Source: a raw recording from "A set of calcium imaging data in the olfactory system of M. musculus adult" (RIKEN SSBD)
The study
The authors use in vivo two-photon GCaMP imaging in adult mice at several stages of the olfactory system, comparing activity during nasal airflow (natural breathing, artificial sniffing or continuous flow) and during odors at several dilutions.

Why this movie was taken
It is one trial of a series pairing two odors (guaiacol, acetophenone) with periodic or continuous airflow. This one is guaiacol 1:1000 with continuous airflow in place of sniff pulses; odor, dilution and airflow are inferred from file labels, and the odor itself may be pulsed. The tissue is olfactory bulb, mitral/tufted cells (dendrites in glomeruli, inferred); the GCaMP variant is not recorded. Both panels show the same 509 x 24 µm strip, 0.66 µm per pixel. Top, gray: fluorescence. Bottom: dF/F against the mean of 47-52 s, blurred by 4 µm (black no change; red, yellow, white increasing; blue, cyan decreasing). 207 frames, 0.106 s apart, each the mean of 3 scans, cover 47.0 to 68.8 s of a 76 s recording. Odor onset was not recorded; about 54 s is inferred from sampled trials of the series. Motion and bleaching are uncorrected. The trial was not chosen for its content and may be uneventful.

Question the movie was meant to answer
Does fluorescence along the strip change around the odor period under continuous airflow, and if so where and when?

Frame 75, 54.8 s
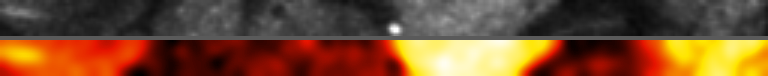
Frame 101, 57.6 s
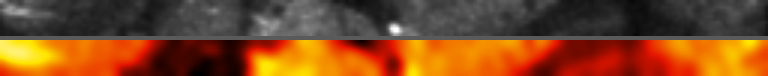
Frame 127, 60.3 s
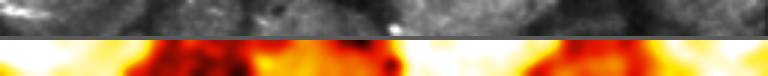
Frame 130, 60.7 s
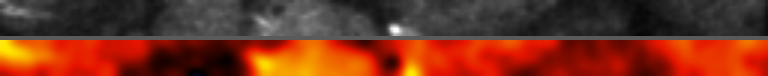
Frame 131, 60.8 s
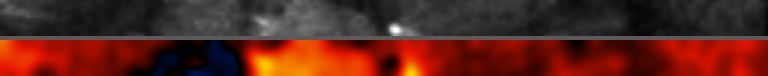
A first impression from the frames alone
One glomerulus-sized domain turns a pulsed odor response into a ramp, a plateau and a seconds-long tail. Seen: three regions more than double at each 0.6 s pulse, while this domain climbs over about 1.5 s to nearly 60%, ripples by only about 5%, stays near 42% at 61.0 s when the pulsing regions are almost empty, and nears baseline only at about 66.4 s. Known: other work reports tonic glutamate input to some glomerulus-odor pairs. Inference: tonic sensory input, recurrent excitation or local odor retention. Slow clearance alone is less likely because sister acetophenone trials made this domain pulse.

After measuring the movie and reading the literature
Slow, long-lasting smell response among fast-pulsing neighbours
In one mouse's olfactory bulb, in both recordings of a pulsed smell, one small region brightened slowly and took about six seconds to fade while its neighbours flickered with every pulse; in four recordings of a different, less diluted smell the same region followed the pulses instead.

In this strip of olfactory bulb, guaiacol at 1:1000 was apparently delivered as ten pulses in steady air. Three domains follow every pulse. A neighbour climbs with a time constant of about 0.8 s, ripples by 9% of its mean against about 50% in the pulsing domains, and keeps 59% of its plateau at 61.3-63 s, when those domains keep 1-7%. It reaches baseline at about 66.3 s. All 24 small blocks inside it carry the tail; none of 11 blocks in a pulsing domain does. The reader was right in shape and timing. But the domain keeps a small pulse ripple, and it is not alone: a weaker domain, a spot by the bright body and a process at its edge also have tails.

The response appears in 2 of 2 guaiacol movies and 0 of 4 acetophenone movies, all in one field. To acetophenone the same pixels respond at once, follow the pulses, adapt, and lie 51-61% below baseline afterwards (the exact figure depends on an unknown detector offset). A test at matched brightness settles the indicator question: from 113-144% they fall by 109-127% within 0.32 s to acetophenone, but by no more than 38-42% to guaiacol. Indicator kinetics, frame averaging and smoothing therefore do not explain the slowness. Out-of-focus light is unlikely, though the spatial match to the domain's acetophenone map is only moderately specific.

The cause is untested. Slow, mostly tonic excitatory drive to this glomerulus is the best-supported inference, at about 60%. Recurrent excitation may prolong it: the fall is slower than the rise and, mainly in the second trial, closer to linear than exponential. Yet passing a neighbour's pulses through one slow stage already gives R2 of 0.87-0.90, so slow integration of ordinary input remains possible. Lingering odor is less likely, since two pulsing domains empty fully within about half a second, but no odor sensor rules it out. Odor and dilution changed together, so "odor-specific" cannot be claimed.

The source paper was not available, and the record holds no text. The nearest paper opened, PMC8059884, already describes slow facilitating rises, tonic signals without sniff coupling, prolonged returns after odor, one glomerulus differing between odors, concentration effects of this kind, and matching slow dynamics in calcium. A companion study found only modest effects of multisynaptic excitation (PMC8578712). What remains is a clean, repeatable example of a known kind, with opposite-signed aftereffects for two stimuli in one domain. Matched dilutions and sensory-axon imaging would be the next test.

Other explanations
1. Recurrent or intrinsic glomerular excitation (external tufted network, metabotropic receptors), about 40% as a contributor, not exclusive of the best explanation. For: rise (0.8 s) faster than decay (about 3 s); decline closer to linear than exponential, clearly in 125 (residual ratio 0.54), slightly in 126 (0.85). Against: published blockade of multisynaptic excitation changed slow glutamate dynamics only modestly (PMC8578712). Untested here.

2. Odor lingering in mucus or tubing and read by a sensitive receptor, about 20%. For: E also has a tail, and A a weak one. Against: C starts slowly and weakly although a very sensitive receptor should lead; D and F empty within about 0.5 s. Untested: no odor sensor.

3. Inhibition from pulsing neighbours masking pulses in C, about 15%. Against: the tail lasts about 5 s after D and F are silent, so this cannot explain the tail. It could explain the small ripple.

4. Out-of-focus light from another structure, about 5%. For: the edge process and the spot are slow too, and the edge process is slower than C; the gap and vessel strips beside C also show part of the tail, at small amplitude, so some spread occurs. Against: even tail in 24 of 24 blocks, with no gradient between left and right halves (0.60 and 0.59).

5. Motion, bleaching or hemodynamics, under 3%: shifts at most 0.6 pixels; both guaiacol trials alike. Hemodynamics was not measured.

6. Slow indicator alone, under 3%: see matched-level falls.

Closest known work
PMC8059884 (passages opened), nearest. Same: mitral/tufted tufts in vivo; one glomerulus sniff-coupled to one odor and tonic to another; slow facilitating rises; prolonged increases returning slowly after offset; higher concentration strengthens adaptation, and weakly responsive glomeruli gain slowly rising responses; slow dynamics match calcium (r 0.87 anesthetised, 0.90 awake). Differs: mainly glutamate, inhaled odor, shorter odor periods, other odors. What is left as new: only this case in calcium, with pulsed odor in apparently steady air, a tail of about 6 s, and the opposite sign of aftereffect for two odor stimuli in one domain.

PMC8578712 (passages opened). Same: diverse slow dynamics. Differs: pharmacology, with modest influence of multisynaptic excitation.

PMC5890244 (passages opened): sister mitral/tufted cells respond diversely to weaker ligands. Differs: spikes of single cells.

PMC3610170 (passages opened): glomerular mitral/tufted GCaMP2 responses modelled as repeated sniff responses with decay. Differs: no slow single glomerulus in the passages read.

PMC6597857 (abstract only): inhalation-linked diversity across cell types.

Patterson et al. 2013, PMC3761593 (could not be opened; cited in PMC4672005): odor "afterimage" in the bulb, a lead known by title only.

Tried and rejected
- Slow indicator alone: rejected by matched-level falls, 4 of 4 acetophenone movies.
- My own earlier argument that C falls below baseline within 0.5 s of the last acetophenone pulse: withdrawn as a kinetics test, since C was already near or below baseline before that pulse (cycle means).
- My earlier spatial correlation over a wider window (0.97 between trials): dropped, because dark borders inflated it; the first-pulse map also gave 0.75 there. Values inside C only are used.
- Motion, repeated frames, saturation.
- "Only one domain has a tail": rejected.
- Single low-pass of neighbour input: incomplete, but R2 up to 0.90.
- Ripple/mean for C in 123 and 124: unusable, because its mean is near zero there; that call's output was also cut off for 123.
- Free-offset exponential fits reached their bounds; zero-baseline fits used.
- Projection, averaging, excerpting: 3-scan means (0.106 s) are fine enough to show full pulses in A, D and F in the same frames, and the matched falls in C, so averaging did not make the slowness. The 4 um blur affects only the lower panel, which I did not measure. The top panel's light smoothing cannot spread light across C. The excerpt includes the return to baseline, but not anything after 68.8 s.

